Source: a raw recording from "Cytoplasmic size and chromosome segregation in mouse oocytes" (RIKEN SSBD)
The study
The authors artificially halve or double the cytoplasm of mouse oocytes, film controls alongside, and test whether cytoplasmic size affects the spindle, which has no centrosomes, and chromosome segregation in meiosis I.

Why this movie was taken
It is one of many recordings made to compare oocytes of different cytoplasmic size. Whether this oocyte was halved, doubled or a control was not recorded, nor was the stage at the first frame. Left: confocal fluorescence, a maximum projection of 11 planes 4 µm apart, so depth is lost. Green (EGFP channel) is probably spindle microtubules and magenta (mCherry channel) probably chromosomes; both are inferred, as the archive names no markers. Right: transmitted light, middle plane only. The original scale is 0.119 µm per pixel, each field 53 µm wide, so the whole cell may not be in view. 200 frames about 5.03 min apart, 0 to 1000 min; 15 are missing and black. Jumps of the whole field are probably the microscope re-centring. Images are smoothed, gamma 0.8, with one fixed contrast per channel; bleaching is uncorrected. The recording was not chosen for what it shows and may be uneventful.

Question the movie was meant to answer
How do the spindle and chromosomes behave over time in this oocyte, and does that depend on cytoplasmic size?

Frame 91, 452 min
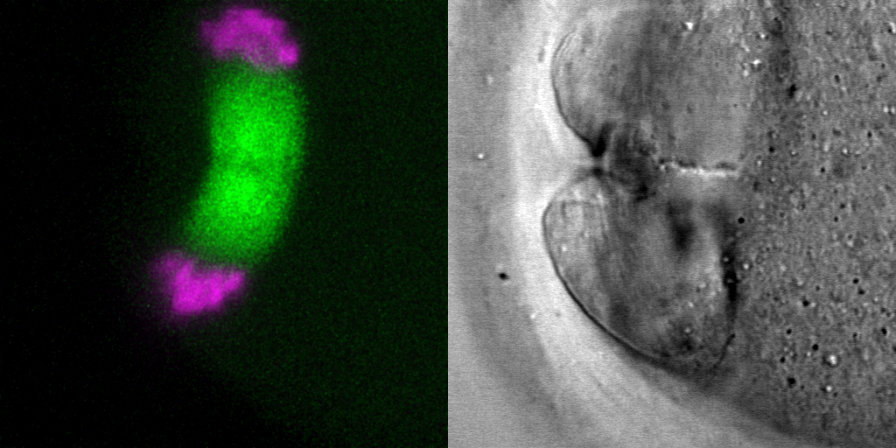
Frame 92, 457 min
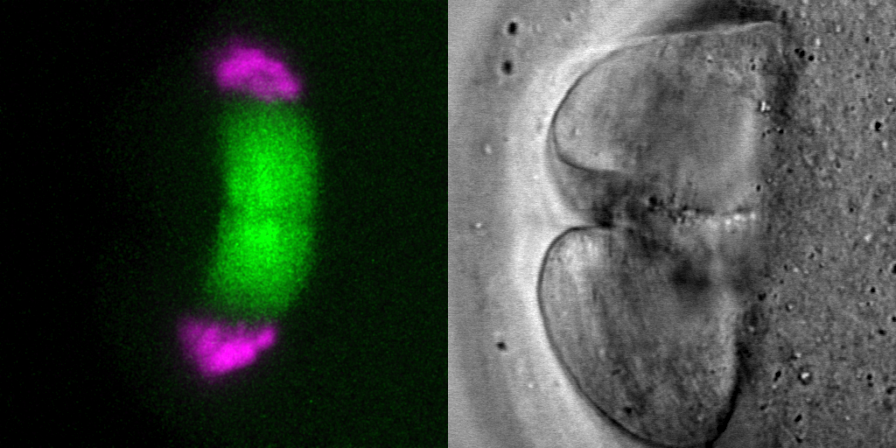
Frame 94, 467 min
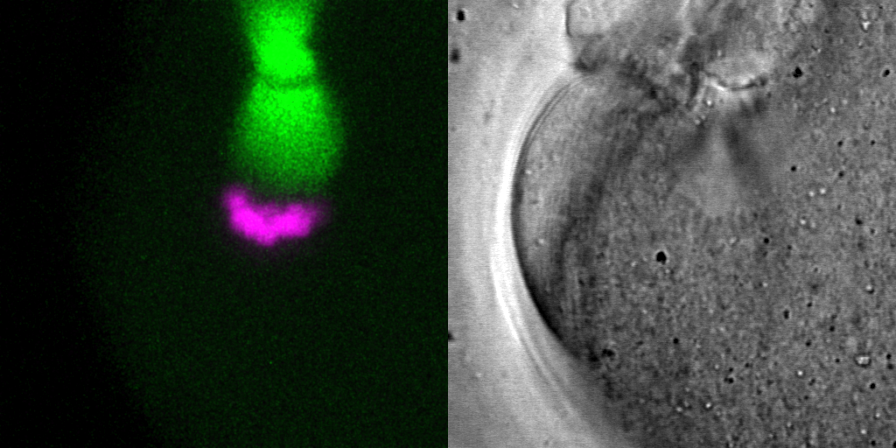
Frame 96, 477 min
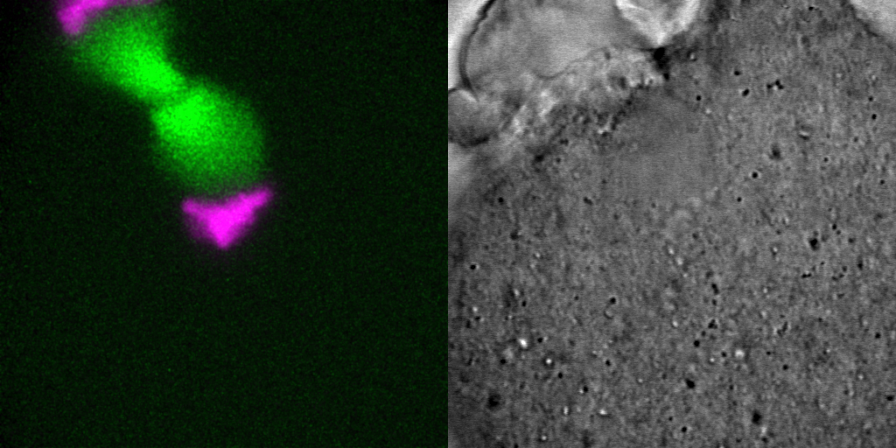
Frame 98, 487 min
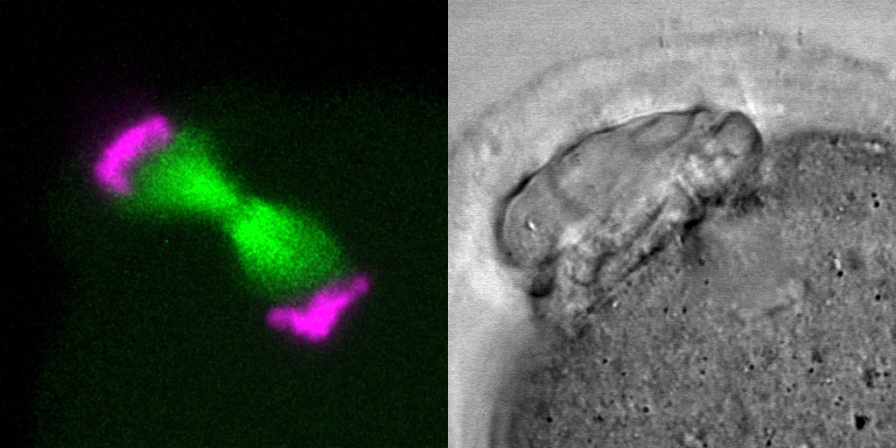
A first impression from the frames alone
Homologues move apart with no visible microtubules poleward of them, as if pushed from the midzone. Seen: by 442 min the poleward microtubule signal is gone and chromosome masses cap the ends of the bundle. Signal is brightest near the midzone and fades toward the chromosomes (457–482 min), yet the sets go from 23 to 32–33 µm apart. Known: in C. elegans oocytes, microtubules between chromosomes can push them apart without functional poles. Inference: late separation here could also be largely interzonal pushing, an economical strategy for an acentrosomal spindle. Weak polar microtubules below the display contrast cannot be excluded.

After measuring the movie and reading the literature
Egg chromosomes separate after spindle pole signal fades
In one mouse egg filmed at five-minute intervals, the two chromosome sets moved apart a last 3-5 µm after the microtubule signal beyond them had faded to about cytoplasm level, but nothing in the film shows whether they were pushed or pulled.

What is missing comes first: no perturbation, tubulin label, pole marker or 3D stack is available, so the force moving the chromosomes cannot be tested, and one check went against my reading.

Homologous chromosomes in this mouse oocyte part at about 432 min and reach a projected separation of 33 µm by 462 min. The first reader saw no spindle signal beyond the chromosomes and suggested pushing from the midzone.

The loss of polar signal is real, but later than stated. At 437 min, 15% and 23% of the spindle's excess green lies poleward of the two sets; at 442 min 2% and 5%; from 447 min below 1%. Just beyond the chromosomes the signal ends within a few counts of the cytoplasm. Separation meanwhile goes 18, 23, 28, 30 and 33 µm, so only the last 3-5 µm happens with the poles effectively invisible. It then falls to about 29.6 µm.

One other movie of the three opened has a measurable anaphase. There the outer set lacks polar signal while separation goes from 26 to 34 µm, but the inner set keeps 5% falling to 2%. In all, 3 of 4 sides in two oocytes. The remaining two movies show no anaphase.

The mechanism does not follow. In the main movie the visible spindle lengthens from 28 to 35 µm between 432 and 437 min, then shortens to 28 µm as the chromosomes continue outward. Their centroids stop at 16.3 µm from the equator, near where the spindle ended at 437 min (16.6 and 18.3 µm). This suggests early elongation followed by arrival at the poles, as published for mouse meiosis I: 8.2 µm elongation in the first phase, poleward movement in both. But in the other oocyte the green lengthens with the chromosomes, 27.7 to 35.0 µm, and even here the bundle core grows about 2 µm. Both favour interzonal elongation. The chromosome edges also pass the earlier spindle ends. I therefore put arrival at the poles at about 55% and late pushing at about 35%.

Unseen microtubules could pull as well as push. The green marker is probably EGFP-Map4, inferred from later work of the same laboratory, and may leave polar microtubules early. The projection could hide a faint remnant, and tilt could change lengths. Cortical bulging at the same minutes is another possible force.

The nearest paper opened is PMC6168559; what remains new is only the measured fading of polar signal before separation ends. Pushing in oocytes is established in C. elegans by ablation. The source paper's full text was not available; its abstract does not mention this.

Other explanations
1. Interzonal pushing as main driver of the late separation (the first reader's inference): about 35%, raised after a check. For: late movement with polar signal near background in 3 of 4 sides; visible interzonal green lengthens with the chromosomes in L26 and slightly in the main movie; final separation exceeds metaphase spindle length (33 against about 25-26 µm); symmetric movement of both sets; precedent with ablation in C. elegans. Against: in the main movie chromosomes outrun the bundle, which fades toward them; no perturbation; the inner set in L26 moves with polar signal remaining.
2. Marker effect, not exclusive, about 25%: green is probably EGFP-Map4 (same laboratory's later papers; not recorded for this file). Map4 leaving polar microtubules, or sparse ones under cytoplasmic haze, would look the same.
3. Cortical or cytoplasmic force as a major contributor, about 20%: bulges and furrow at 437-457 min; formin F-actin moves the whole anaphase spindle in mouse oocytes.
4. Change of tilt in the projection as sole cause, below 10%: it can change projected length and cannot be corrected here, and probably contributes to the fall after 462 min.

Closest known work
- Nearest: PMC6168559 (opened), mouse oocyte MI at 5-min intervals. Same: elongation of 8.2 µm in the first phase, chromosomes still moving poleward in the second, final spindle about 37 µm. Left as new: a measurement of poleward signal falling to about background before separation ends (3 of 4 sides, 2 oocytes); the passages read do not measure it.
- PMC5684144 (opened): C. elegans oocyte; central-spindle pushing shown by ablation, pole remnants disassemble. Same geometry; causal test present there, absent here.
- PMC9282850 (opened): mouse meiosis II; cites FitzHarris 2012 for anaphase B right after anaphase onset in mouse and human oocytes, and describes interpolar sliding pushing chromosomes from the midzone. FitzHarris 2012 was not opened.
- PMC7341875 (opened): control mouse MI spindles elongate about 7.2 µm.
- PMC7253481 (opened): Prc1 at the anaphase I midzone; EGFP-Map4 used.
- PMC2664963 (opened): mouse meiosis II; taxol blocks poleward movement though a furrow forms over the midzone, so a midzone alone is not sufficient there.

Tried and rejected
- Display contrast as the cause: rejected; the same measure reads 179-267 at frame 88 and 40 at frame 92.
- Relative-threshold edges are biased by the brightening midzone; replaced by fixed thresholds.
- My claim that the green bundle does not lengthen with the chromosomes: tested in L26 and rejected there; kept only for the main movie at the low threshold.
- L26 frames 105-107: sets overlap in projection, discarded; the equator search failed at frames 109-110, and its thresholds 200-350 at frame 120 fail because the bundle breaks up.
- Main frames 96-101, upper side: far band lies outside the cell (2-3 counts), not used.
- Meiosis II gives no second test: no meiosis II anaphase seen in the supplied stills or frames checked.
- Projection and excerpting: an 11-plane maximum projection can hide faint polar microtubules under cytoplasm and change lengths by tilt, and 5-min sampling leaves each step on one frame. It is unlikely to create the whole fall, from 179-267 to about 40, but it could hide a weak remnant. No 3D stack is available to test this.
- One search failed, quota used up.

